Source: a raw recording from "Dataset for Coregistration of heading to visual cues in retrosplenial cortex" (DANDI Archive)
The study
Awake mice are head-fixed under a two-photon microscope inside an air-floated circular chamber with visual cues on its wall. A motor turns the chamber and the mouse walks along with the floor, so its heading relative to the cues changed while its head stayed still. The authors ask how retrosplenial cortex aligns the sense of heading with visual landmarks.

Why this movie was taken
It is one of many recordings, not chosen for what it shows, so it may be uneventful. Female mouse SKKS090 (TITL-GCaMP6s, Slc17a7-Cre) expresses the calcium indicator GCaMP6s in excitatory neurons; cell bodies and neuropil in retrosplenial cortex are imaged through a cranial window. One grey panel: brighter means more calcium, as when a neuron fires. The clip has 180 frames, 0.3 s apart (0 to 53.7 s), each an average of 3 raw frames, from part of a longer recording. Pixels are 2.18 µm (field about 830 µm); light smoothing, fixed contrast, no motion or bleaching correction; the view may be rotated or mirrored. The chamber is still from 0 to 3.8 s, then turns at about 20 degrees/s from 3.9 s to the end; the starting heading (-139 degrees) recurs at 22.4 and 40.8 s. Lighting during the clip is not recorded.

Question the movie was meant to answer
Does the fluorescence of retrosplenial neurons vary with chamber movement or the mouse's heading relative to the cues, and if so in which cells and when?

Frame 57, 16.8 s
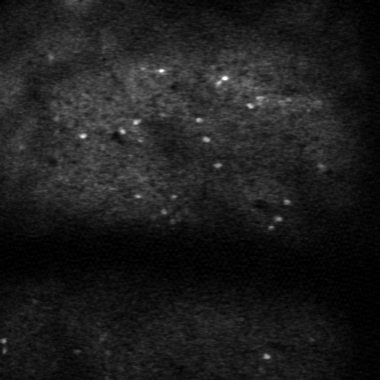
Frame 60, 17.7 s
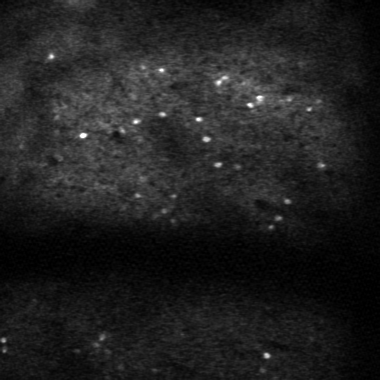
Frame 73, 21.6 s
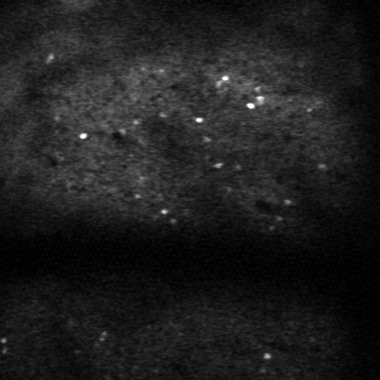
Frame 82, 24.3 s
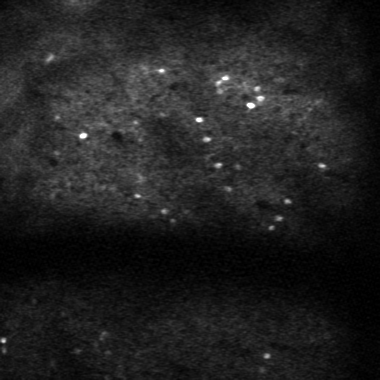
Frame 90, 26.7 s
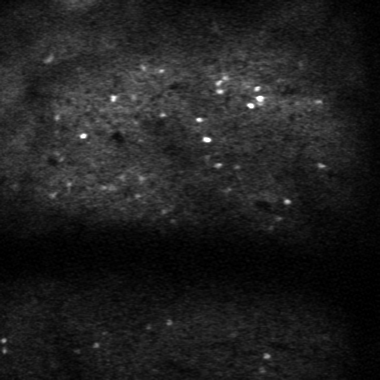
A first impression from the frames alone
Some neurons brighten about every half turn, not once per turn. Seen: the tissue-edge neuron is bright near 25, 34, 43.5-44 and 53 s, and is weak or absent at 28-32 s and at 51.9 s. One outer-group neuron strengthens at nearly the same times (25.8, 33.6-34.2, 43.2-44.7, weakly 53.7 s), and the notes place another focus shift at 15.9 s. Successive gaps are about 9-9.5 s, and a full turn takes 18.4 s, so the spacing is close to 180 degrees. The notes treated 25/44 and 34/53 as two separate once-per-turn series, but one cell carries both. Known: bidirectional cells with two opposite preferred directions have been reported in rat dysgranular retrosplenial cortex in a two-fold symmetric environment. Inference: either two-fold tuning to cues that look alike on opposite sides, or a twice-per-turn mechanical or postural disturbance that moves the focal plane. The second is at least as likely, because the fine tissue structure shifts at several of these times. The series covers only four or five cycles, and other focus shifts (18.9, 27.6, 30.3 s) fall off the rhythm.

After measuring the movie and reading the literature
Half-turn brightening in one neuron, not established
One brain cell had its four largest brightenings about half a chamber turn apart, but five smaller ones fell elsewhere and nothing like it appeared in another clip of the same tissue, so a response to two opposite directions is possible but not shown.

Tests that would decide this cannot be run here: many turns, known lighting and cue layout, and depth. The clip holds 2.7 turns.

Retrosplenial cortex helps anchor heading to landmarks, and some of its cells prefer two opposite directions where surroundings look the same from both sides. The reader suspected that, or a disturbance twice per turn.

What is seen: one neuron at the tissue edge has its four largest rises at 24.9, 33.6, 43.2 and 53.1 s, at headings close to -90 and +81 degrees. This alignment is tighter than random times give (R 0.987, p 0.001), and of 22 cells with four or more onsets only this one reaches it. But the slots were chosen after looking. The same cell rises five more times elsewhere, and all nine onsets show no two-fold preference (p about 0.55). The slots at 6.5 and 15.9 s are empty. Outer cell 2 has a marginal half-turn component (p 0.04, uncorrected). Outer cell 3 has none, though it is near its display ceiling from about 20 to 34 s. Across the field 10 of 141 cells pass, with 7 nominally expected.

In another clip of the same field neither the edge cell nor outer cell 2 has a half-turn component. That is weak evidence: the edge cell is dim there, and heading tuning in general did not repeat between these clips. In another mouse 74 of 177 cells follow a rhythm near two cycles per turn, as whole-field surges with image movement. Movement regressors lower it but do not abolish it, and a link to heading is undecided (p 0.087).

Cause: rises of the edge cell and outer cells 1 and 2 correlate with distant cells even after image-shift speed is removed (0.31, 0.50 and 0.40). Yet only 1 of the 4 large onsets falls within a second of a distant-cell burst, so shared bursts do not account for the series. Separate cell bodies brighten, which favours calcium, but texture dips at some onsets leave a small depth change open. Movement or arousal is untested.

Processing: averaging three frames and light smoothing blur timing by tenths of a second and cannot make a 9 s rhythm. Display clipping can flatten bright cells, and a short excerpt can make a few events look periodic.

The source paper has 180-degree cells under symmetric cues over many turns. A half-turn response at another kind of wall would be new, but is not shown. Coincidence within irregular, partly shared activity is my leading reading, about 60%.

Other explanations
1. Two-fold heading or landmark tuning, about 12%. For: four-onset alignment, residual amplitude. Against: 5 of 9 onsets elsewhere, first-turn slots empty, no repeat in 552. By the Methods a single-cue wall is not two-fold symmetric; which wall this file used is stated only as 'wall cues'.

2. Focus or tissue shift, about 18%. For: non-cell texture correlation dips at 24.9 s (edge patch, 8th percentile), 33.6 s (wide, 9th) and 43.2 s (wide, 4th). Against: edge patch ordinary at 43.2 s (55th); lateral shift at most 1.26 px; edge rises do not follow shift speed (r 0.06). Depth was not measured, and the 53.1 s onset was too near the clip's end for the texture test.

3. Chamber wobble or posture locked to angle, about 10%. In 541, regressing shift lowers the mean two-cycle fraction from 0.178 to 0.115, and adding the population mean to 0.077, so movement explains part. In the main movie shift has no two-cycle peak.

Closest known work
Nearest: PMC10082791 (opened). Same set-up and region, 180-degree bimodal RSC cells, but with symmetric cues and many turns. What would be new is bimodality at a wall without two-fold symmetry; that is not established here, and this wall's layout is not stated.

PMC9761682 (opened): rat RSC tuning mirrors environmental symmetry; multidirectionality not reported in naive rats in single compartments.

PMC10238096 (opened): neuromodulatory axons track whisking, walking and pupil; analogy for shared bursts only. PMC7318612 (opened): axial motion alters two-photon intensity, mainly for synapses and little for cell bodies.

Abstract only: PMC6055052 (model of Jacob et al. 2017 bidirectional cells), PMC11399390 (POR and RSC codes for symmetry).

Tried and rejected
- First ROIs were misplaced by the sheet header; one registration attempt failed.
- My first version said three of four onsets fall on population bursts. That used bursts including all cells; with distant cells only and a 1 s limit it is 1 of 4, so the claim was withdrawn.
- Heading-lag correlation at 180 degrees: 0.7% of cells above 0.4; edge 0.19, outer 2 0.26.
- Population event vectors: a bump near 180 degrees of about 0.06, like other lags.
- Sensitivity: the test finds 74 of 177 cells in 541. The symmetric-cue movie 549 gave 5 of 154, so it is not a positive control; its lighting is unknown.
- 553 versus 552 heading tuning: -0.013 at zero shift, so short clips did not give repeatable tuning; failure to repeat is therefore weak evidence.
- Population rises go with image movement in 541, 600 and 546 (peak r 0.50-0.58) and weakly in 549 (0.29), 552 (0.20) and the main movie (0.24).

